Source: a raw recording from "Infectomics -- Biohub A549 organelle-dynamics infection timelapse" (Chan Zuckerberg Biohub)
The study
A collection of live A549 human lung adenocarcinoma cells carrying fluorescent reporters, imaged in 3D over time on the Mantis label-free and light-sheet microscope, to follow cell organisation with and without flavivirus. With this marker there are 16 fields of Zika virus at MOI 5 (well B4) and 4 uninfected fields (well A4).

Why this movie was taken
It is one Zika field among many, not chosen for what it shows. Left: fluorescence, green = G3BP1 (cytosolic; gathers in stress granules), magenta = pAL17, a viral infection reporter. The record does not describe its design; in general such flavivirus sensors are anchored in the endoplasmic reticulum and move to the nucleus when the viral protease cuts them. Right: label-free phase of the same field, one plane. 67 frames, 30 min apart, taken as 3 to 36 h after infection; virus was added before the first frame. 0.227 µm per pixel. Fluorescence is a projection that may not span the whole cell depth, at gamma 0.7 and fixed contrast; the brightest parts can saturate. No correction for bleaching, drift or focus. Fields of one well may overlap.

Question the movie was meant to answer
Do G3BP1 distribution, the reporter's location and cell appearance change after Zika virus is added, and if so when and in which cells?

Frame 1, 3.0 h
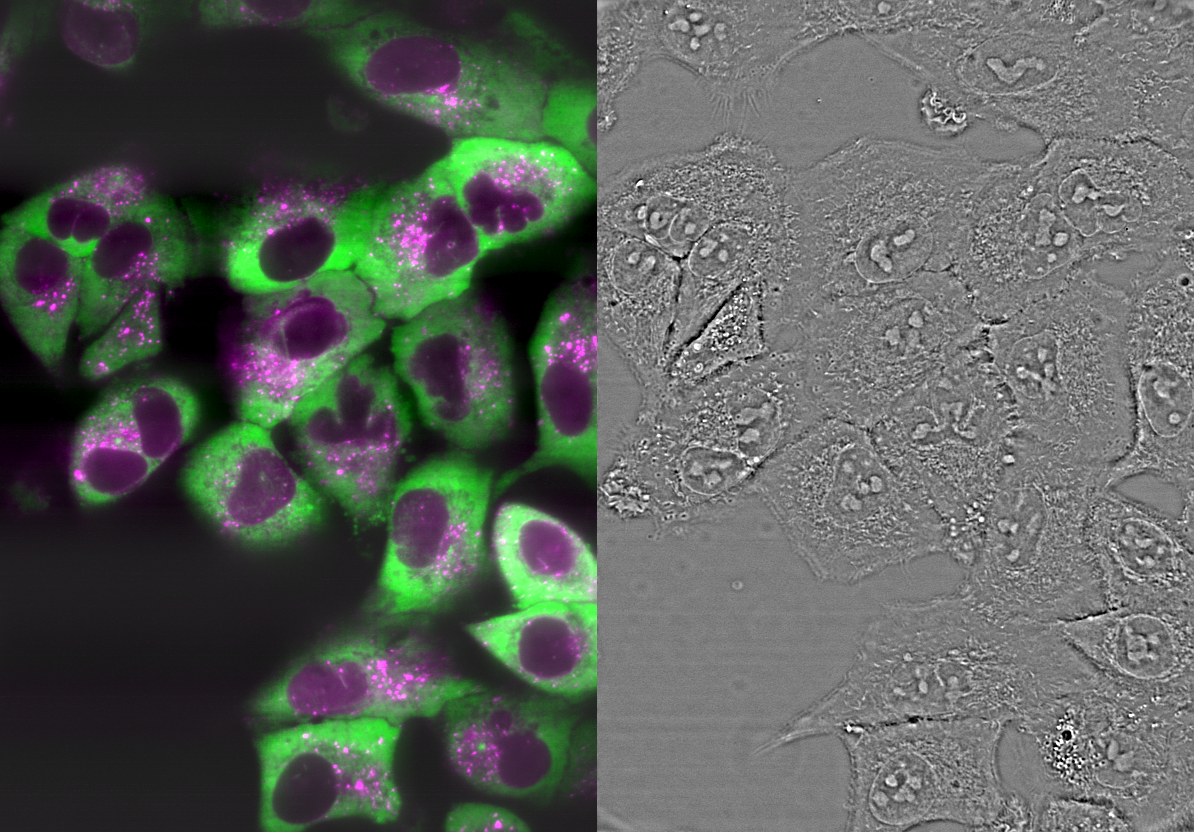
These A549 lung epithelial cells are still in a resting state three hours after Zika virus was added, with neither reporter showing a clear response. G3BP1, an RNA-binding protein, is spread through the cytosol and kept out of the nuclei. When translation initiation stalls and mRNAs leave ribosomes, G3BP1 normally condenses with them into stress granules; I see no convincing ones here, so most cells are probably translating normally. Its level differs widely between neighbours, which probably reflects uneven reporter expression.

Zika virus replicates on ER membranes, where its NS2B-NS3 protease cuts the viral polyprotein. If pAL17 works like related sensors, that protease would free it to enter the nucleus. For now pAL17 sits mostly in puncta clustered beside the nucleus, perhaps endolysosomes or reporter aggregates rather than a plain ER network. Nuclei already carry a dim signal, so infection must be judged as a rise above this baseline.

In phase, most cells are flat and spread, in contact with neighbours, with distinct nucleoli and granular cytoplasm. Several nuclei are deeply lobed, and a few cells seem to hold two; this early, such shapes more likely reflect this cancer line than infection. Other work suggests Zika can restrain stress-granule assembly, so infected cells need not form them.

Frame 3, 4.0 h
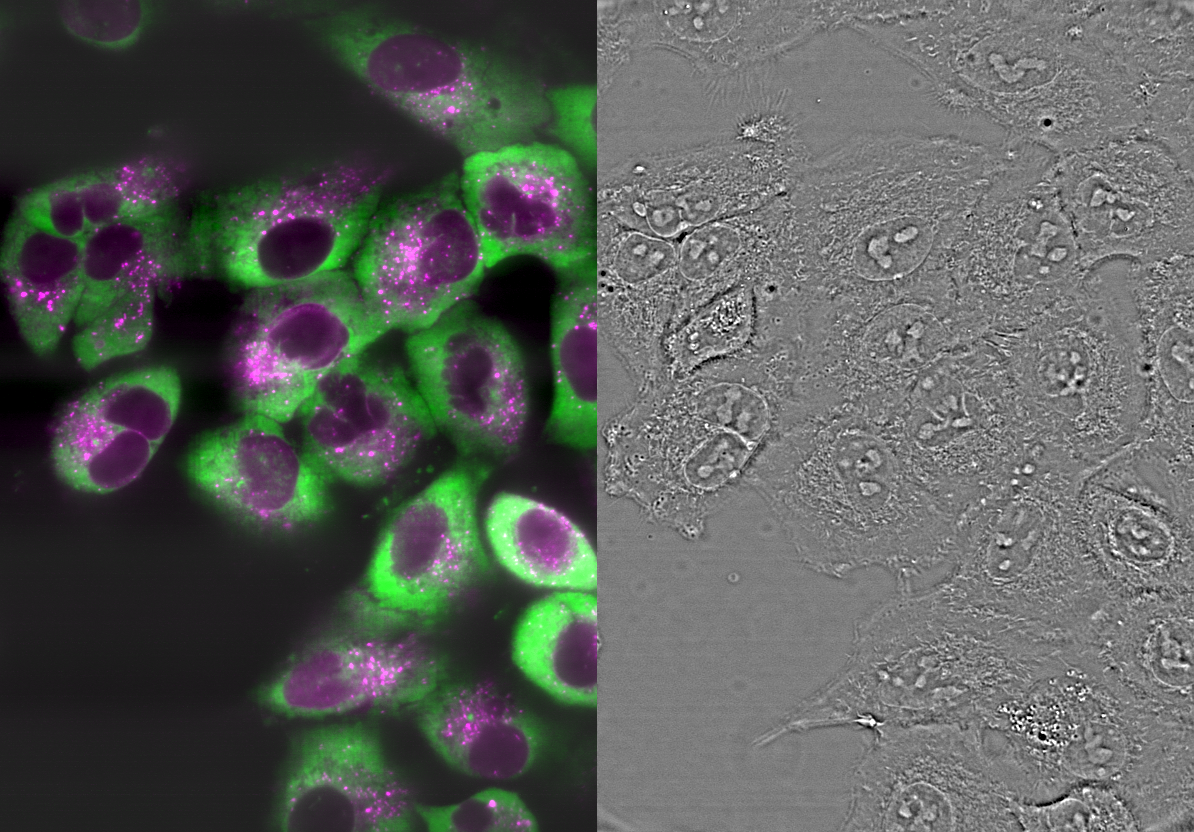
The A549 cells spend this hour crawling and reshaping, with no convincing infection response. One strongly G3BP1-positive cell pulls in its pointed process within the first half hour and stays rounded at that edge. A gap also widens beside the upper cell with the lobed nucleus. This looks like ordinary actomyosin-driven protrusion and retraction, with nuclei, lobed ones included, changing outline as they are carried along.

pAL17 remains in perinuclear puncta, with no sustained nuclear rise, so there is no sign of protease cleavage yet. If the virus has entered, it is probably still building enough polyprotein and protease to detect. In one lower cell, the puncta lie in the same region as dark, refractile granules that loosen from a tight cluster into a wider patch. This modestly favours a vesicular, perhaps endolysosomal, location.

G3BP1 stays mostly diffuse. That same cell keeps a single small G3BP1 spot throughout, too isolated to call a stress-granule response. The lowest cell's dimming could simply reflect its moving or leaving focus.

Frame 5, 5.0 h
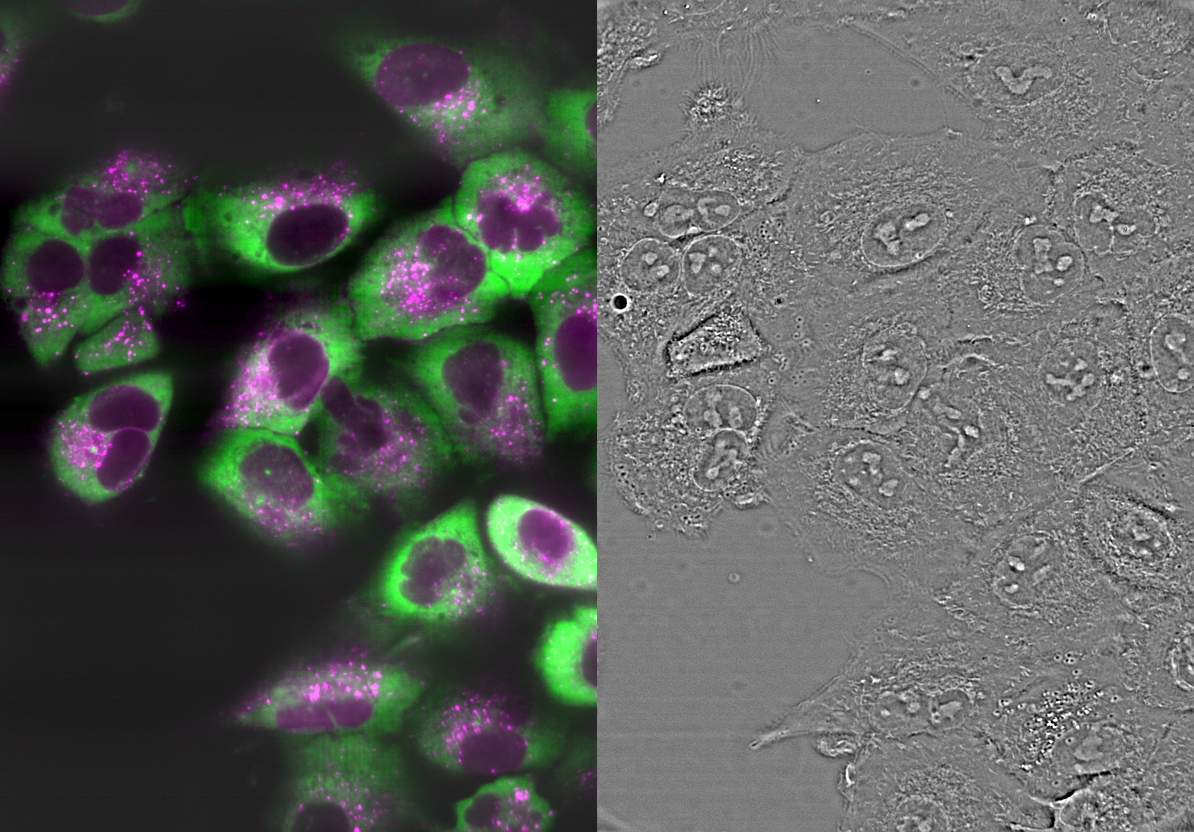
The A549 cells reseal their sheet this hour, still with no convincing infection response. Cells bordering the gap below the upper lobed-nucleus cell spread into it, so that G3BP1-filled cytoplasm leaves only a small opening by 5.0 h; phase shows cell material where there was bare substrate. Last hour's widening was therefore transient, as expected of living epithelial cells that repeatedly retract and re-extend actin-rich edges.

Nuclei also remodel. One strongly G3BP1-positive lower cell goes from a smooth oval nucleus to a scalloped one as its cytoplasm draws in, while a kidney-shaped nucleus above it fills out. Changing cytoskeletal forces on a compliant envelope could do this, although a shift in focus may exaggerate it. Lobing is thus a poor infection marker here.

pAL17 stays in perinuclear puncta without a sustained nuclear rise, and G3BP1 remains mostly diffuse. One cell shows a lone G3BP1 spot over its nucleus; it is not a stress-granule response.

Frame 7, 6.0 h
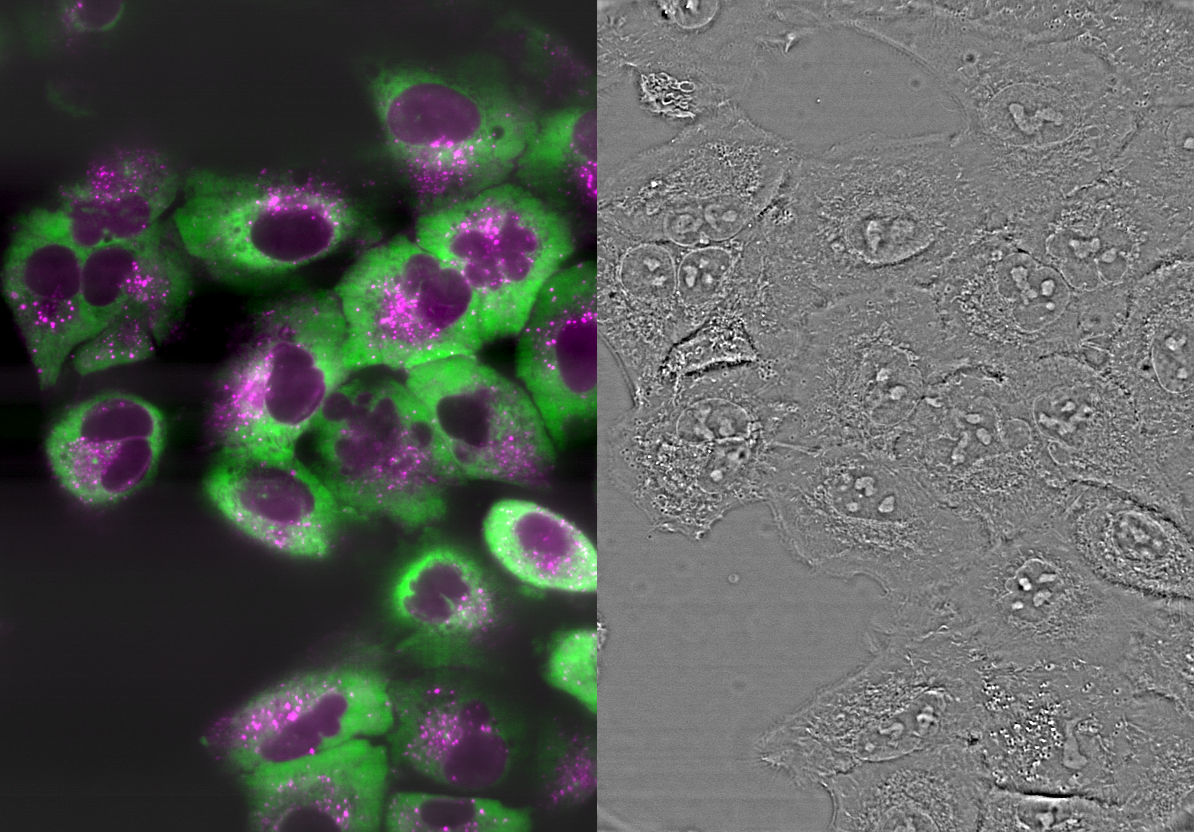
The A549 cells keep remodelling their nuclei and margins, still with no convincing infection response. The central, weakly G3BP1-positive cell changes most. Its elongated, notched nucleus gains several rounded lobes by 5.5 h, and by 6.0 h small round bodies seem to sit apart from the main mass. They could be lobes joined outside the imaged depth, micronuclei or G3BP1-excluding vacuoles; without a nuclear pAL17 rise, I would not attribute them to Zika.

In the cell below and to its left, the lone G3BP1 spot over the nucleus fades, and faint streaks cross the nucleus instead. This fits cytosol caught in shifting folds of the nuclear envelope better than a stress granule, though a focus change could contribute.

At the lower free edge, the spindle-shaped cell broadens as its narrow tail shortens, probably through actin-driven spreading. G3BP1 looks brighter in several cells but remains diffuse, so changes in thickness or focus are likelier than a stress response. pAL17 stays in perinuclear puncta, so protease activity remains undetected.

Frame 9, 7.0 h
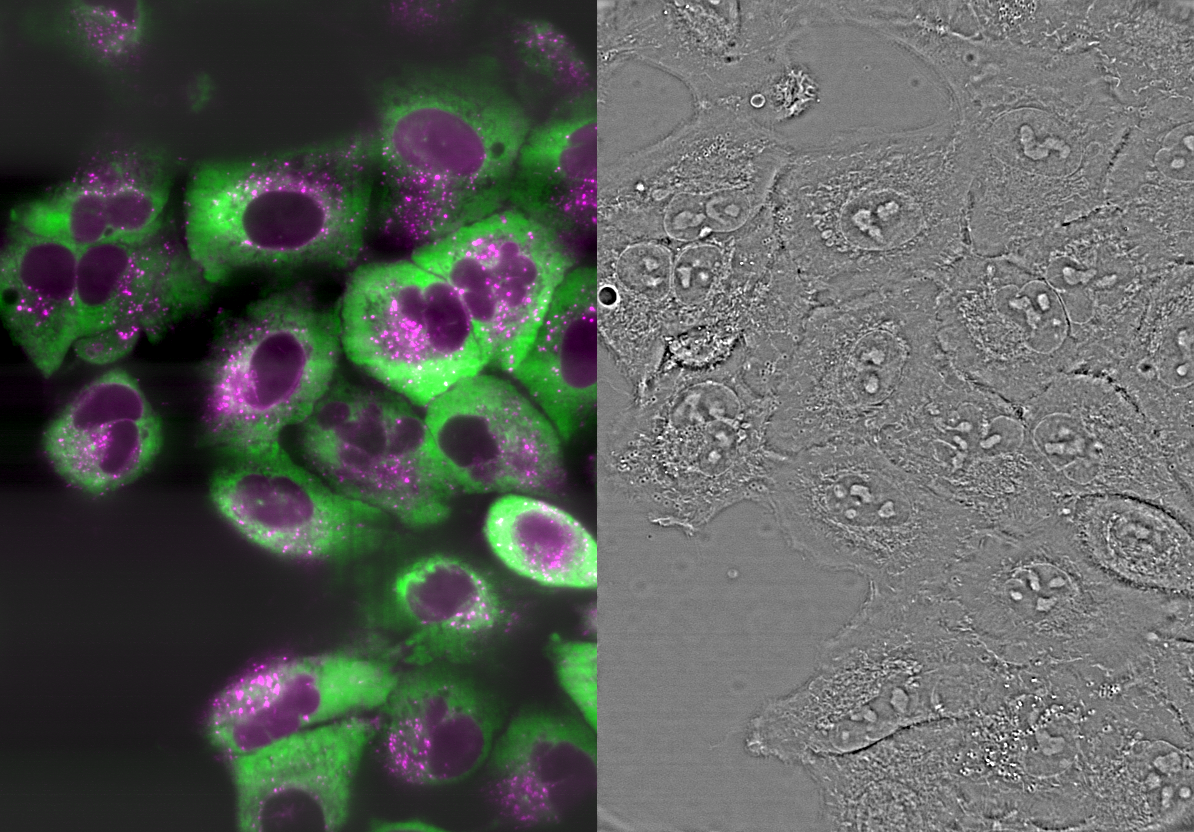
The A549 nuclei keep changing shape, with no convincing infection response. In the central cell, the cluster of small G3BP1-excluding bodies gives way by 6.5 h to fewer, larger lobes, which persist at 7.0 h. Phase shows nucleoli across this region, which favours lobes of a deformable nucleus over vacuoles, though it does not show that all of them connect. The lower cell's scalloped nucleus smooths to an oval by 7.0 h, so this deformation is reversible, consistent with shifting cytoskeletal forces, although a focus change could contribute.

The upper central cell spreads its tapered end into a broad margin, probably through actin-driven protrusion.

In the lower cell with refractile granules, these gather at 6.5 h and then disperse by 7.0 h, while pAL17 puncta stay beside the nucleus. That weakens my earlier link between the two. The strongly G3BP1-positive oval cell keeps its raised nuclear pAL17 signal, but without a clear increase this is not evidence of cleavage. G3BP1 remains mostly diffuse.

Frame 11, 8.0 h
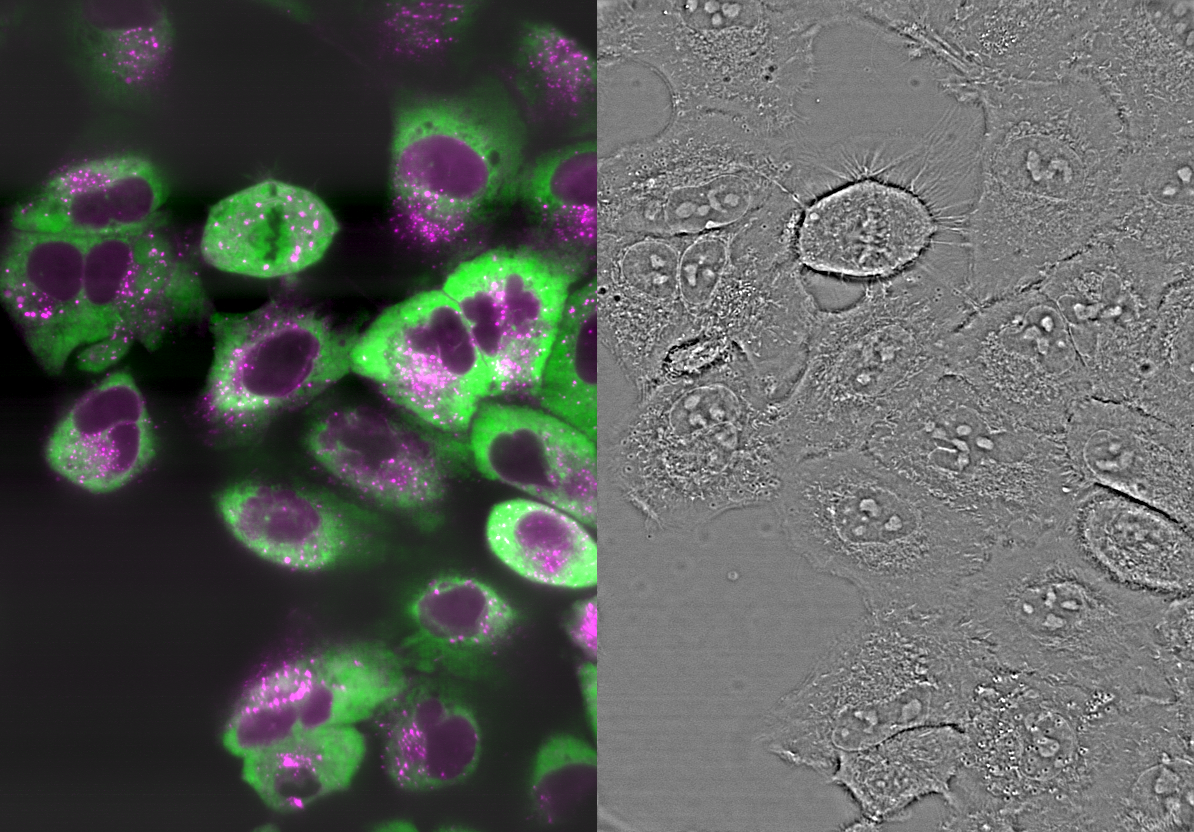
The upper central A549 cell enters mitosis and reaches metaphase within the hour. Its sharply bounded nucleus at 7.0 h gives way by 7.5 h to a ragged central zone containing pAL17 puncta, consistent with envelope breakdown. By 8.0 h its chromosomes form a narrow, G3BP1-excluding plate. Cortical tension has probably rounded the cell, while thin retraction fibres still tether it to the substrate. The pAL17 puncta scatter, probably because organelles normally gathered beside the nucleus disperse in mitosis; this is not reporter cleavage.

A second cell, at the lower margin, has probably divided: it rounds up with a dark transverse band by 7.5 h, then by 8.0 h is a small, respreading cell with a compact nucleus. Its sister is not identifiable, so I did not see division itself.

Cell-cycle progression shows that these two cells are not arrested, but not that they are uninfected. Elsewhere G3BP1 stays diffuse without a sustained nuclear pAL17 rise.

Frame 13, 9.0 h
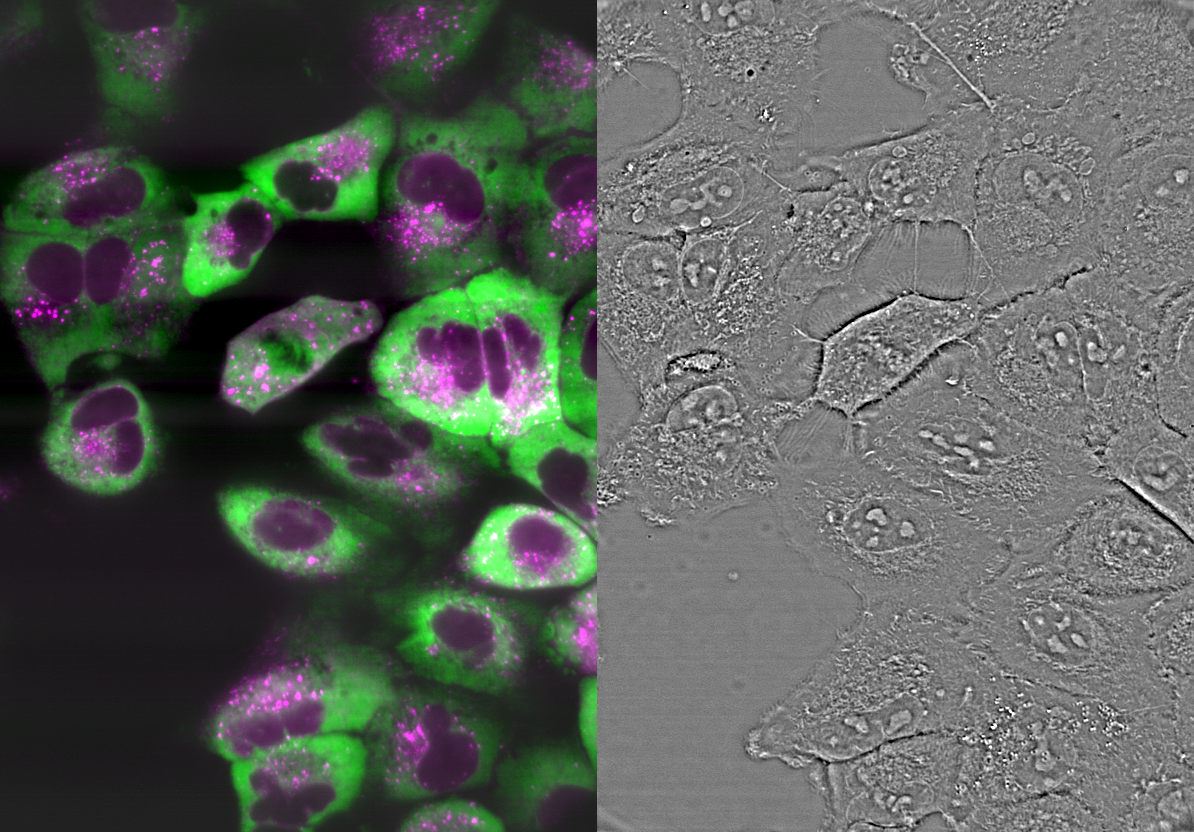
The upper central A549 cell completes division. By 8.5 h its chromosomes lie in two separated, G3BP1-excluding masses, one per daughter; by 9.0 h both daughters have respread with sharply bounded nuclei and pAL17 puncta regathered beside them. These newborn nuclei are already lobed, so some lobing probably arises as envelopes reform around chromosomes, further weakening it as an infection sign.

A second cell, just below, enters mitosis. Its smooth oval nucleus at 8.5 h becomes a ragged chromosome zone by 9.0 h, while the cell draws in, leaving thin fibres attached to the substrate, and its puncta scatter. This resembles prometaphase.

The dim nuclear pAL17 signal seems to disperse through this mitotic cell's cytoplasm, and the newborn nuclei look darker than older neighbours. The baseline may therefore include a soluble nuclear pool, released at envelope breakdown and slowly reimported. Recovery after division could then mimic protease cleavage.

Elsewhere I see no sustained nuclear rise; G3BP1 stays largely diffuse, and pale spots in the bright pair probably reflect overlap with pAL17 puncta.

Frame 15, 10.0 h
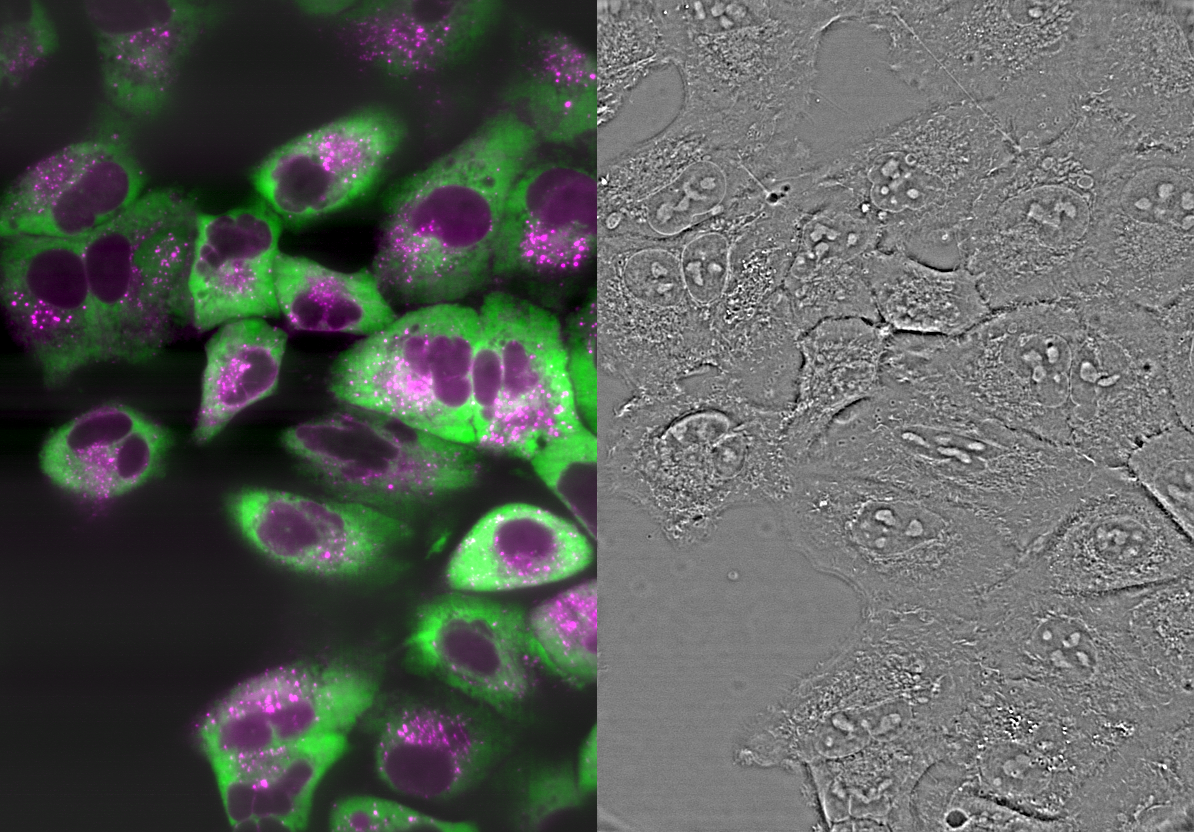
The second mitotic A549 cell completes division this hour. By 9.5 h it has rounded and pinched into a dumbbell, presumably through contraction of an actomyosin ring after chromosome separation. By 10.0 h two daughters have flattened, with sharply bounded nuclei, pAL17 puncta regathered beside them and much of the nearby gap filled. Entry, furrowing and respreading on a similar schedule to the first division suggest that the cell-cycle machinery remains intact.

The first division's daughters diverge in nuclear shape: the lower nucleus goes from notched to a cluster of lobes, while the upper becomes rounder. Lobing is therefore also remodelled after envelope reassembly. Their nuclei regain some dim pAL17 signal, consistent with reimport, but the newest nuclei already carry signal, so recovery may not be slow; overlying puncta could contribute.

In the bright central pair, G3BP1 dims as the cells broaden, and the pale spots now look mainly like pAL17 puncta, which supports overlap over stress granules. I see no sustained nuclear rise beyond baseline, so protease activity remains undetected.

